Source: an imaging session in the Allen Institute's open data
# Each picture sets its own level of inhibitory activity in upper visual cortex

In the top 200 µm of this mouse's primary visual cortex, half of the active inhibitory neurons were busier in front of a blank screen than during a visual task. The task's eight pictures did not turn them down equally. Each picture, flashed again and again, held the group at its own level, and the gap between the highest and lowest levels was about four times the ripple made by a single flash. Nearly two thirds of these cells agreed on which picture allowed the most activity. A second, smaller group did the reverse: its members were driven by pictures, had individual preferences and fluctuated almost independently.

The column therefore seems to hold two kinds of inhibitory activity, a slow signal shared across the upper layers and a faster one that differs from cell to cell. The mouse's habit of running hard and braking to lick made it possible to ask how both relate to decisions, rewards and movement.

## The circuit and the experiment

Cortical inhibitory neurons fall into a few families, known from other work. Parvalbumin (PV) cells inhibit the cell bodies of excitatory neurons and tend to follow local activity. Somatostatin (SST) cells inhibit dendrites. Vasoactive intestinal peptide (VIP) cells, which are commonest in the upper layers, mainly inhibit SST cells and are inhibited by them in return. Layer 1 has further types. Here the calcium indicator jGCaMP8s was targeted to all inhibitory neurons, so the families were seen together but without labels. Every family assignment below is an inference.

The recording comes from one four-month-old female mouse in the Allen Institute's Learning mFISH project. Eight planes, 400 µm wide and 36 to 331 µm deep, were each imaged about 11 times a second, yielding 404 cell bodies with clear signals. Activity is given as ΔF/F, where 0.10 means 10% brighter than the cell's low level during the task. Values are corrected for brain movement, inferred from the signals themselves, unless stated otherwise, and ± marks a standard error.

The mouse saw five minutes of grey, an hour of task, five more minutes of grey, and ten passes of a 30-second film. In the task a natural picture flashed for 250 ms every 750 ms. Licking 150 to 750 ms after a change of picture earned water, and licking too early postponed the change. This was a late training stage, and no flashes were omitted.

The mouse ran for 85% of the task, at a median of 36 cm/s, and stopped about every six seconds, usually to lick. It earned water on only 77 of 208 changes (37%), but that score understates what it saw. When running, it stopped after 77% of changes and 16% of comparable repeats. It braked about 0.23 s after a change, yet its first lick came at a median of 0.76 s, just as the reward window closed. Of its 131 misses, 61 were stops followed by a lick within 1.5 s. Braking is therefore the better report of detection.

## 1. Half of the upper inhibitory cells prefer a blank screen

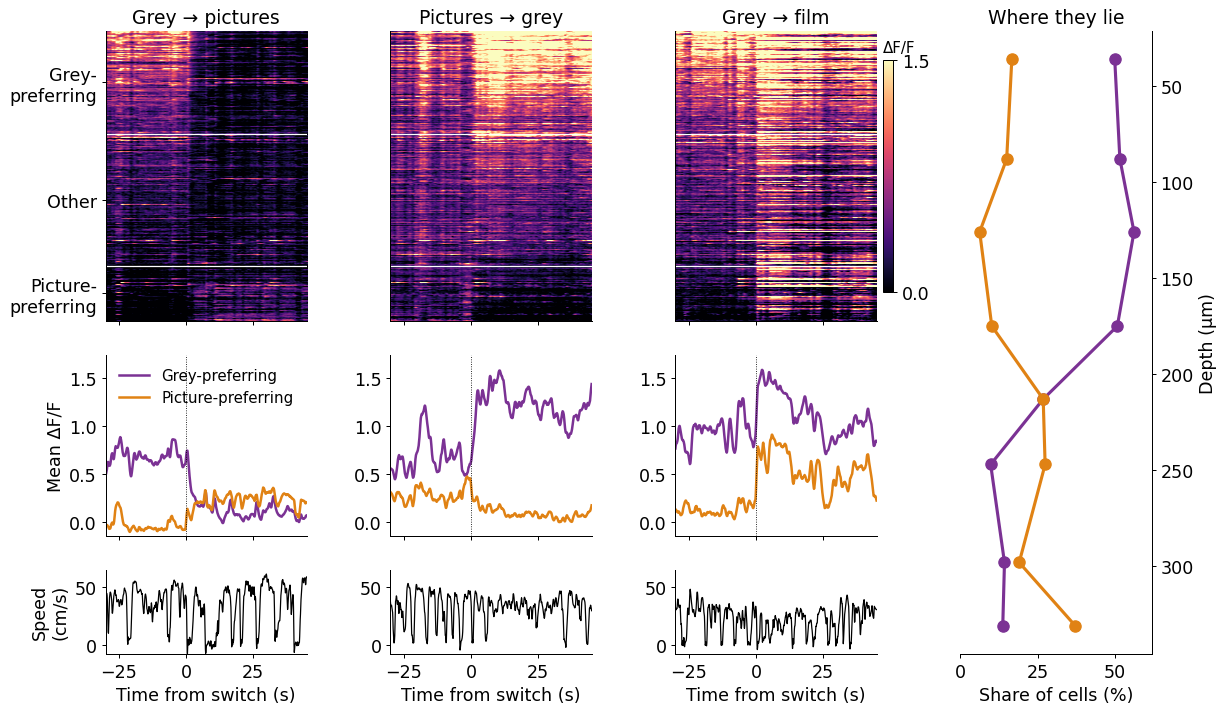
The figure shows all cells at the three switches of stimulus, with group means and running speed beneath and depth at the right. In all, 144 cells (36%) were at least 0.10 more active on grey than in the neighbouring minutes of the task, both at its start and at its end. I call these grey-preferring. Another 77 (19%) showed the opposite at both boundaries and are picture-preferring. The labels mark two ends of a continuum, with 183 cells in between.

A cell's preference was stable across the hour (correlation 0.74 between the two boundaries). Arbitrary boundaries placed in mid-task typically produced only 2 grey-preferring and 10 picture-preferring cells, though a rare placement rivalled the real picture-preferring count. When the flashes began, the grey-preferring group fell from 0.71 to 0.19, and was halfway there in 1.4 s. It then drifted upward through the hour, for unknown reasons. When the flashes ended, it rose from 0.53 to about 1.1, halfway in about a second, overshooting to 1.33 at first and staying high for the full five minutes. Each switch happened once, and started or ended the task along with the pictures.

Running does not explain this. The comparison uses only moments of running, and speed was 43 cm/s on both sides of the first boundary. Nor does light from the surrounding mesh of axons and dendrites, which brightened by about 2% on grey while these cell bodies brightened by about 20% in raw terms.

Depth mattered sharply. Grey-preferring cells made up 50–56% of each of the four planes from 36 to 175 µm, 27% at 213 µm, and only 10–14% below. Picture-preferring cells rose from 11% of cells above 200 µm to 28% beneath. Grey-preferring cell bodies in the upper planes were about 116 µm² in cross-section, no smaller than their neighbours.

Shallow position and suppression by pictures point to VIP cells, probably joined by layer 1 types. VIP cells are known to be suppressed by high-contrast gratings, with SST cells tuned the opposite way (Millman et al., 2020). A likely mechanism is a steady excitation in the alert animal, which pictures oppose by recruiting other inhibitory cells.

## 2. The same cells stay active during a film

Grey-preferring cells were not silenced by everything visual. After its first pass, the film held them at 0.83 on average, close to their 0.94 on the preceding grey and well above their 0.48 late in the task. Individual cells varied: 56 fell more than 0.2 below their grey level and 29 rose that far above it. Picture-preferring cells rose from 0.10 to 0.32.

The film also made the two groups rise and fall together (correlation 0.78 between their mean time courses). Its first ten seconds lifted 84% of all cells above their grey level on the first pass, but only about half on later ones. The population averaged 0.84 on the first pass and 0.56 on later ones, although the mouse ran no faster on the first.

So the opposition between the groups depends on the stimulus or its setting. In this task, VIP cells are known to be suppressed by familiar pictures and driven by novel ones (Garrett et al., 2020). The film may escape suppression because it is less familiar, because it moves, or because it is outside the task. This session cannot separate these.

## 3. Each picture sets a level that the group shares

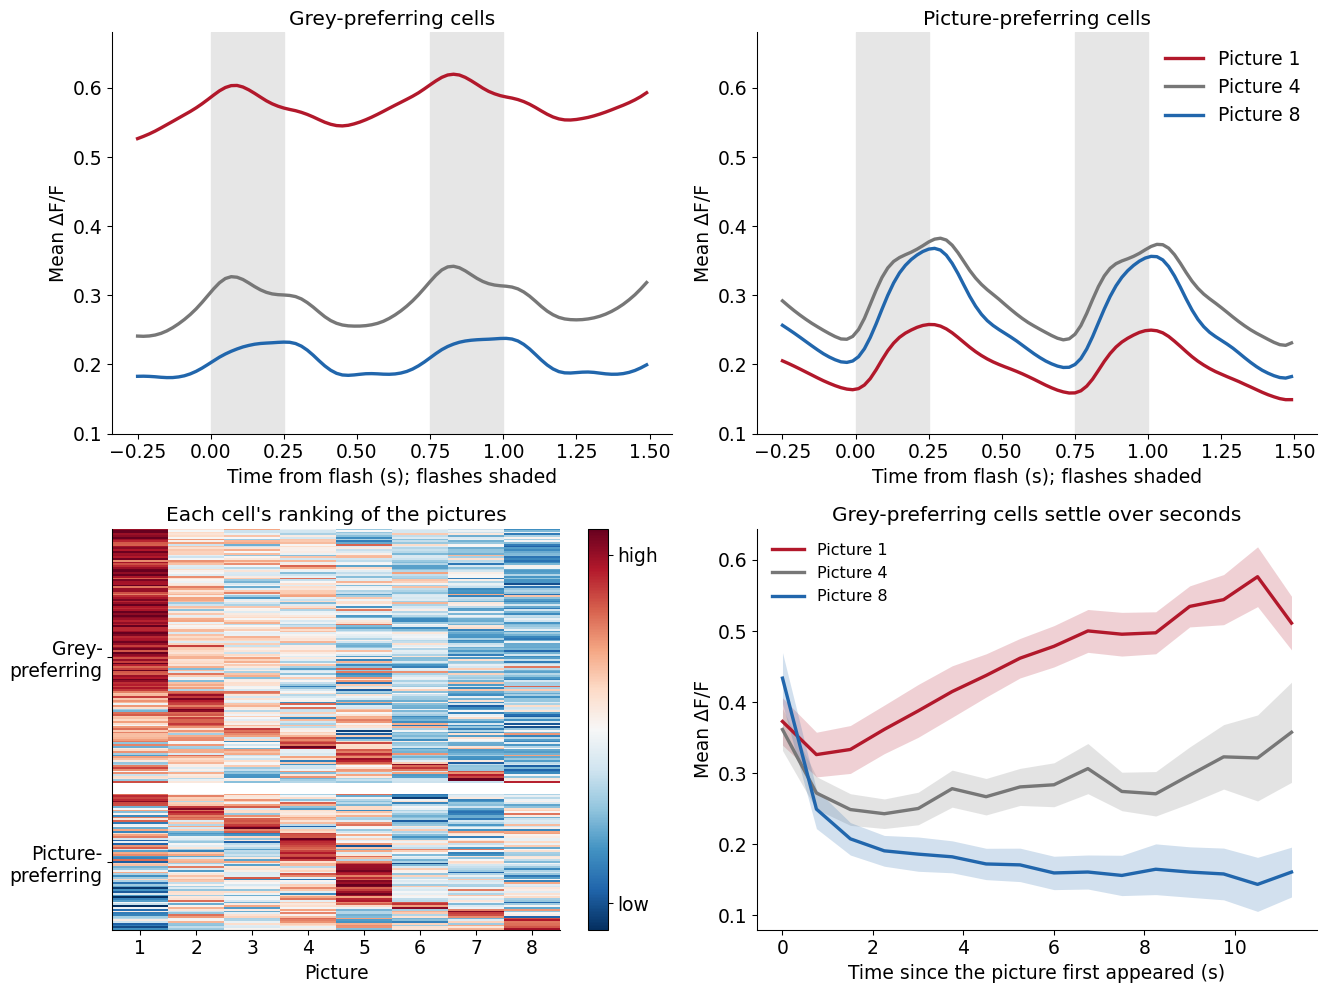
Pictures are numbered here by how much activity they left in the grey-preferring group. The top panels show plain averages for three of them, during running. After allowing for speed and slow drift, the group sat at 0.51 under picture 1 and 0.20 under picture 8, while each flash moved it by only about 0.07. These levels come from the middle 50 minutes of the task, which played no part in choosing the cells. Allowing for recent rewards and stops barely changed them. Picture identity accounted for 48% of the variation left by speed and drift across 186 runs of a repeated picture, against about 4% by chance.

The cells largely agreed, as the lower left panel shows. Of the 144, 92 were most active under picture 1, and only one under picture 8. Picture-preferring cells spread their favourites over all eight, the most popular winning 23 of 77. Measured on separate halves of the data, the preferences of two grey-preferring cells correlated at 0.37 on average, and those of two picture-preferring cells at 0.09.

Agreement did not erase detail. From the grey-preferring cells alone, the current picture could be identified on 98% of held-out flashes, even late in the grey gap. Lingering calcium contributes to that, so it is not evidence of memory.

Picture 1 behaved like a partial blank. The more a cell preferred grey, the more it favoured picture 1 (correlation 0.55 over all cells), and picture 1 gave the picture-preferring group its lowest level. My guess is that it has little contrast in the patch of visual field this column serves; the pictures were not available to check. Over all eight pictures, however, the two groups showed no clear seesaw (correlation −0.14), though eight are too few to exclude one. If the suppression is local, it may come from a subset of the picture-preferring cells.

## 4. Activity climbs in each gap and creeps up during long waits

The two groups took turns within each flash cycle. Picture-preferring cells rose at onset, typically peaked about 0.29 s later, just after the picture vanished, and decayed through the gap. About half of them (40 of 77) made an extra climb around the picture's end, which could be an offset response or a late part of the onset response. Grey-preferring cells typically reached their low point near 0.5 s, then climbed until about 0.09 s into the next flash. This climb in the gap appeared in 86 of 144 grey-preferring cells and 9 of 77 picture-preferring cells. It matches the ramp described in VIP cells for familiar pictures (Garrett et al., 2020), and could be simple recovery from inhibition with no anticipation involved.

The lower right panel shows the group settling after a change. After a switch to picture 8, it fell most of the way within two seconds, helped by the stop that this picture always provoked. After a switch to picture 1, it climbed for about ten, but drinking slowed that climb: without a reward it was half done in about two seconds. Only pictures 1 and 2 gave a clear rise over these first ten seconds; the other six together gave none (0.01 ± 0.01).

A more general rise came later, when early licks kept one picture repeating. In 41 such long waits, grey-preferring cells were 0.13 ± 0.02 higher beyond 20 s than at 3 to 11 s, after allowing for speed and drift, and they rose in 35 of the 41. Picture-preferring cells did not (−0.01 ± 0.01). This is far too slow to be indicator lag. One candidate is fatigue in the synapses that suppress them. Another is arousal growing as the mouse waits.

## 5. A change is signalled whether or not the mouse acts on it

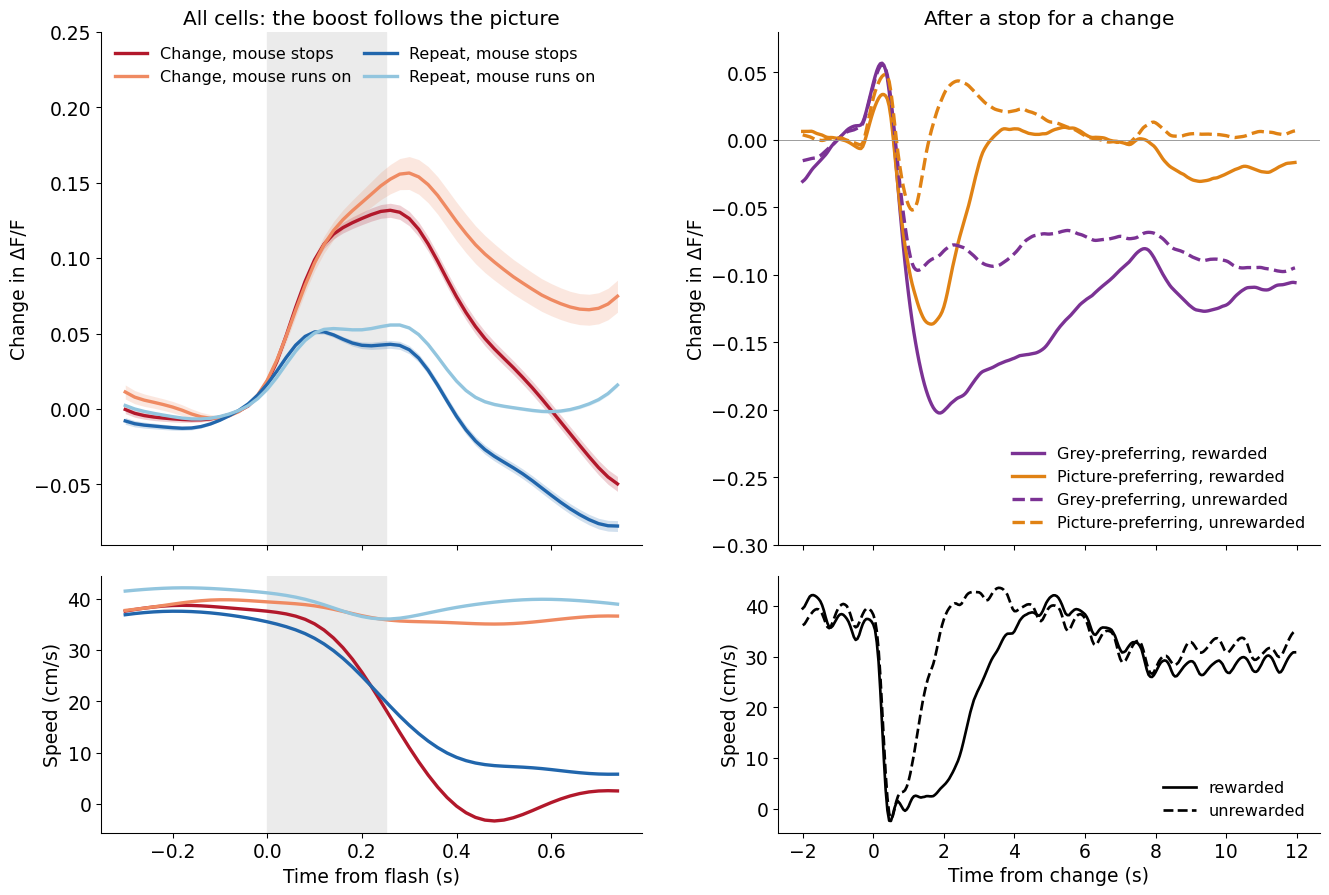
A changed picture evoked 2.4 times the response of the same picture repeated (0.096 against 0.040), and 322 of the 404 cells showed a significant boost. Picture-preferring cells went from 0.10 to 0.17, and grey-preferring cells from 0.013 to 0.064. Even picture 8, the strongest suppressor, first gave the grey-preferring group a boost. Excitation by something new and suppression by something sustained thus arrive in sequence in the same cells.

The boost followed the screen and not the decision, as the left panels show. It measured 0.060 ± 0.003 on the 141 changes that made the mouse stop, and 0.066 ± 0.006 on the 37 it ran straight through. It was absent (−0.011) on 361 repeats at which the mouse stopped by mistake. A readout of the population, tested on held-out stretches and set to flag 5% of repeats, caught 98% of changes with a stop and 97% of those without. It flagged only 6% of the mistaken stops.

Ignored changes were not random lapses. The running mouse stopped for only 5 of 25 changes to one picture, but for all 25 to each of two others. Even comparing the same pictures, however, the boost was no smaller when it ran on.

The slow level was no clear guide to behaviour either. The mouse stopped for 88% of changes when grey-preferring activity was in its top third beforehand and 68% in its bottom third. That link was no longer reliable once the identities of the old and new pictures were allowed for.

The probable source of the boost is fresh, unadapted excitatory input. Since it was intact on ignored changes, the choice of which pictures to stop for was probably made beyond this circuit.

## 6. Reward is followed by quiet

VIP cells across the cortex are activated by reward early in learning (Szadai et al., 2022). No such wave appeared here. The mouse's late licks provide a control, because 63 rewarded stops could be compared with 77 unrewarded stops that also followed a change. During drinking, 247 cells fell below both their earlier level and their level after unrewarded stops. Only 11 rose, four of them grey-preferring.

Much of that fall may reflect standing still for longer, since running resumed at 2.9 s with reward and 1.4 s without. But the groups recovered differently, as the right panels show. Four to six seconds after the change, speed was the same in both cases (39 and 38 cm/s) and picture-preferring cells showed no trace of the reward (0.01 ± 0.01). Grey-preferring cells were still 0.07 ± 0.02 lower after reward, allowing for picture and starting level. That difference had shrunk by about eight seconds, although the group stayed below its pre-change level after both kinds of stop.

An expected reward in a practised animal may simply not recruit these cells. The lingering dip could be a brief relaxation of arousal, or slow recovery from the longer stop.

## 7. Stopping lowers activity mainly when pictures are on

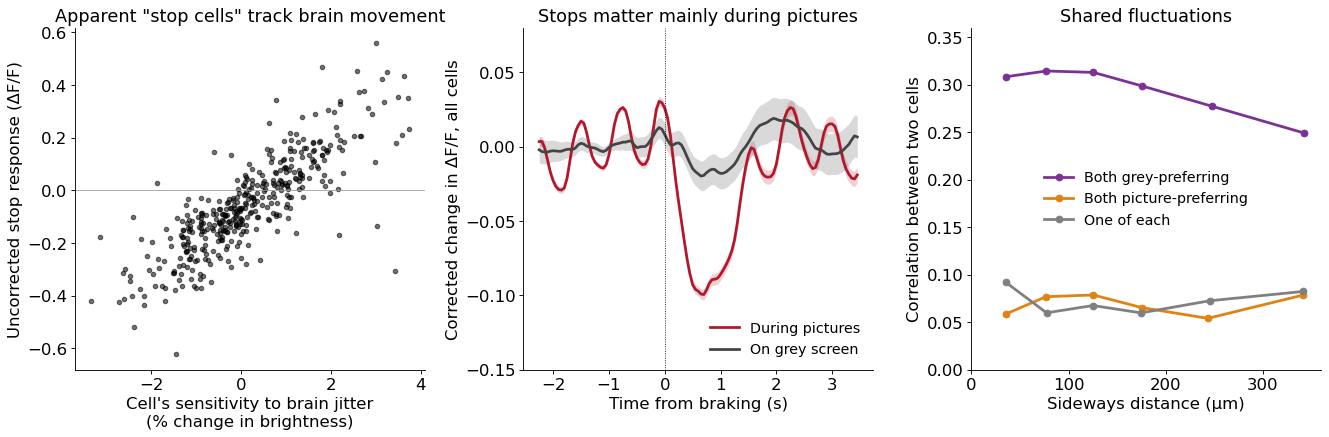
At first sight, 76 cells were excited by stopping, brightening by more than 0.10. Most of this was probably the brain shifting. During steady running, cells flickered in two opposite directions faster than calcium signals readily change, as expected if they lay just above or below the plane of focus. Each cell's share in that jitter predicted its apparent stop response (correlation 0.83, left panel). With the shift removed, only about 10 to 20 such cells remained, and residual movement could explain those too.

What survived was a broad dip that depended on the screen (middle panel). Over 359 unrewarded stops away from any change, the population fell by 0.089 ± 0.003. Over 70 stops on grey, it fell by only 0.02 ± 0.01, although the loss of speed, the licking and the brain shift were similar. Stops on grey were self-timed, however, whereas most in the task were triggered by a flash. The surrounding mesh of processes, which should be less sensitive to focus, showed the same contrast. Both groups dipped during pictures. That argues against the mouse merely shutting its eyes, which should have released the grey-preferring cells.

One reading is that running scales visually driven excitation within about a second. Earlier work on running found a different dividing line: its effect on inhibitory cells differed between darkness and light, but not between a grey screen and gratings (Pakan et al., 2016). That study also sits poorly with the VIP label, since most VIP cells there followed running even in darkness, whereas the grey-preferring group dipped only slightly on grey (0.02 to 0.04). These pauses may be too brief, or too alert, to count as rest.

## 8. Grey-preferring cells fluctuate together across the field

With the effects of picture, speed and drift removed, two grey-preferring cells still fluctuated together from flash to flash, with a mean correlation of 0.30 (right panel). Two picture-preferring cells correlated at only 0.07, no more than mixed pairs. The contrast held within the upper planes alone (0.34 against 0.06), so it is not a by-product of depth.

Distance mattered little. For grey-preferring cells in different planes, the correlation fell from 0.31 within 50 µm sideways to 0.25 beyond 300 µm, a small decline but more than shuffled positions gave. It fell from 0.33 between neighbouring planes to 0.21 across 200 µm or more, but mostly because the few deep members were loosely coupled even to one another. Allowing for that, it lost about 0.02 per 100 µm in either direction. Mixed pairs were not negatively correlated, which counts against a simple seesaw between the groups.

Such wide sharing suggests a common input, perhaps acetylcholine or feedback from higher areas reaching the upper layers. Arousal is a strong candidate, but pupil size was unavailable to test it.

## What this suggests

In this one session, a shallow population of inhibitory cells carried a shared level that was high on grey, set differently by each picture, rising during long waits and lower after reward. If these are largely VIP cells, they would release excitatory dendrites from inhibition across the whole patch when local input is weak or has gone unchanged for a while. That is a guess, since neither excitatory cells nor molecular identities were available. The measured lesson is that the grey gap between flashes is not a neutral baseline: the state of inhibition that greets each new picture depends on which picture filled the preceding seconds.

